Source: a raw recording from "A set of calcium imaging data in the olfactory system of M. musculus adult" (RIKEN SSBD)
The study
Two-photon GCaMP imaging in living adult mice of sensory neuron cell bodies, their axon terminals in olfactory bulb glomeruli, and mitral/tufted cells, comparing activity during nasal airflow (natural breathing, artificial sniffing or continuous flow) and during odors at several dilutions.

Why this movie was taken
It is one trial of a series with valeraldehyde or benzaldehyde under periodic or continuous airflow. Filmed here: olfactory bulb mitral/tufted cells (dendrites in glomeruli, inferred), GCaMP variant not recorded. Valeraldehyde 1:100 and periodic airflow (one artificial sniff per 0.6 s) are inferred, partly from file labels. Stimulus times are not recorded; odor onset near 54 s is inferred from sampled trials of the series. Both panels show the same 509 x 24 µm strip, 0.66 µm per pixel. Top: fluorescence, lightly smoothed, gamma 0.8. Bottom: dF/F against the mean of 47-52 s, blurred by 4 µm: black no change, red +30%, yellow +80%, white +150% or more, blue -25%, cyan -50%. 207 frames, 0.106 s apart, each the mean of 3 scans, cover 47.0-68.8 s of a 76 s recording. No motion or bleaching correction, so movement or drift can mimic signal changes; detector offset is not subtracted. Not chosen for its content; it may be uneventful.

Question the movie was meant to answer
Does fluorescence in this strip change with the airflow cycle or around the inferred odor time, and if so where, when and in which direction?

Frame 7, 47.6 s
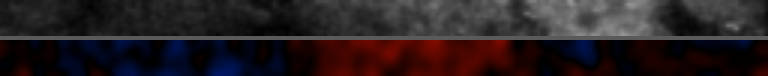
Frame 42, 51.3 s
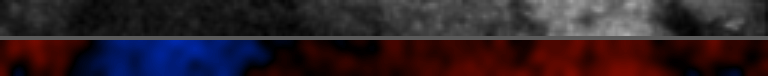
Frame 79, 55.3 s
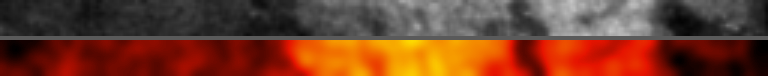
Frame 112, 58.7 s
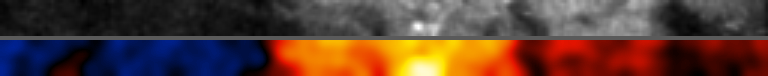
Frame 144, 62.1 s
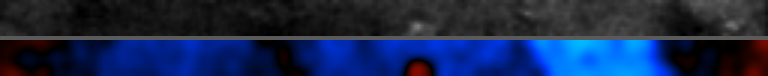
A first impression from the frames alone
The dim stretch responds to the first odor sniff only, so the odor map sharpens within about one sniff. Seen: near 55.0 s the whole dim stretch rises by roughly a third or more with its neighbours. It is weakly positive at 55.3 s. At 55.7 s it is around or below baseline while the broad domain is high again in its second burst, and it stays slightly negative through 60.7 s. Scattered light from the neighbours should have recurred at the second burst, so it cannot explain much of the first rise. Inference: a broad first-sniff excitation may recruit interglomerular inhibition before the next sniff. An onset transient from odor-valve switching, or very fast receptor adaptation, would also fit. The notes report loss of the early rise but do not single out this one-sniff selectivity.

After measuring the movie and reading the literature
First-sniff burst fades fast; inhibition not shown
One patch of the mouse smell center responds most strongly to the first sniff of odor in all six recordings and fades quickly, but in five of six some response is left at the second sniff, and in two it lasts until the odor ends, so the patch is not simply switched off after one sniff.

What could not be tested comes first. There is no blank-valve, sensory-terminal or drug trial, the source paper could not be read, and airflow mode is confounded with trial order. The cause of what follows is therefore open.

The stretch left of the broad domain belongs to the odor response in all six movies: the first odor cycle gives its largest mean response in 6 of 6, 23-79 SD above baseline cycles. In four of six it drops to half within 0.21-0.32 s of the peak. The first reader saw a real and fast decline. It fills the stretch (10 of 10 sub-blocks in 159 and 158), is not in-plane movement (6 of 6, with positive control), and is not scatter, since the broad domain's second burst is larger than its first while dim has largely dropped.

'First sniff only' is too strong. The second cycle is still above baseline in 5 of 6; only 158 obeys the strict statement. In 159 the second peak is about half the first, and smaller pulses continue every sniff, about 0.18 s ahead of the broad domain. Seven of nine later stills fell among the two lowest frames of their cycle, which exaggerated the silence.

Nor is the stretch generally pruned from the map. With continuous airflow, valeraldehyde holds it above baseline in every odor cycle in 2 of 2 trials. Late in odor its fluorescence is similar in both modes, while its starting level is nearly twice as high under pulses, so part of the negativity in 159 and 158 comes from the baseline.

Several measurements go against a simple adapting-glomerulus account. In 153, with continuous airflow and no pulse-raised baseline, dim falls 11 SD below baseline while the broad domain remains active. In 158 late-odor level equals the level after odor. Benzaldehyde baselines are not raised by pulses. Real suppression therefore exists in some trials, and lateral inhibition is a fair candidate for it (about 25%), although the low level outlasts the odor in all six and is absent during odor in 156 and 157.

Could processing make it? Each frame averages three scans (0.106 s), short against a 0.6 s sniff. Detector offset shrinks dF/F but does not change its sign; the panel and gray signals agree. The 0.6 s spacing of the stills affected the impression, not the transient.

Nearest opened work: PMC8059884 shows adapting and persisting glomeruli side by side, with patterns changing within about a sniff, largely in glutamate input; PMC4672005 shows abrupt change after the first sniff. What is left is one territory's dependence on odor and airflow, in one strip. I score it low.

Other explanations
1. Interglomerular inhibition recruited by the first sniff (first reader). For: 158 and 153 go clearly below baseline while the broad domain is still active; in 153 this happens without airflow pulses. Against: in 156 and 157 an equally active broad domain (0.46-0.47 in cycle 1) leaves dim positive throughout; low levels outlast odor. Untested. About 25% as a main contributor.
2. Odor-valve or flow transient. For: a first-cycle peak in 6 of 6, both odors. Against: size differs by odor and mode, and the bright territory dips first in 153. No blank trial. About 8%.
3. Scattered light. Against: cycle-2 dissociation in 159 and 158, and a phase lead that grows when scatter is subtracted. About 2%.
4. Motion, focus or display. In-plane motion at most 1 px in 6 of 6; focus change not tested, though the airflow-phase differences between neighboring territories argue against it. About 3%.
5. Baseline-normalization alone. Explains part of the negativity in 159 and 158, not the decline in continuous trials. About 2% as sole cause.

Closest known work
Nearest opened: PMC8059884 (passages): glutamate and calcium on mitral/tufted dendrites in glomeruli over repeated inhalations. Transient, adapting, sustained, facilitating and suppressive (including excitation then suppression, 3.5% of glutamate glomerulus-odor pairs) responses occur side by side for one odor; across-glomerulus patterns decorrelate from the second 387-ms bin; largely already present in glutamate input. Same: one glomerulus fades while a neighbor persists and the map changes within about a sniff. Differs: no periodic versus continuous flow.
PMC4672005 (opened passages): awake mitral/tufted spikes 'changed abruptly after the first sniff', to an effective 3- to 10-fold lower concentration. Same: first-sniff dominance. Differs: spikes, intensity coding.
PMC6597857 opened, single inhalations, little bearing. PMC4585128 and PMC6397952: abstracts only.
Left as new: only this one territory's dependence on odor and airflow mode (one strip, six trials), possibly already in the unread source paper.

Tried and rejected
Scatter coefficients 0-0.2 do not remove the dim rhythm. First decay fits (0.5-0.9 s) used a one-cycle running mean that lengthened them; unsmoothed fits give 0.29-0.49 s in 159, 158, 154, 153 and 0.69-0.74 s in 156, 157. A rhythm-subtracted peak analysis was not used for peaks, because a phase shift alone produces false peaks; its cycle means agree with the unsubtracted ones. The first motion test failed for 153 (registration lost) and was replaced by a bounded search with a positive control. The claim that all stills were at lows: rejected, 7 of 9. The claim that benzaldehyde suppression only accompanies collapse of the broad domain: rejected, since dim fell first in 153 and 154.

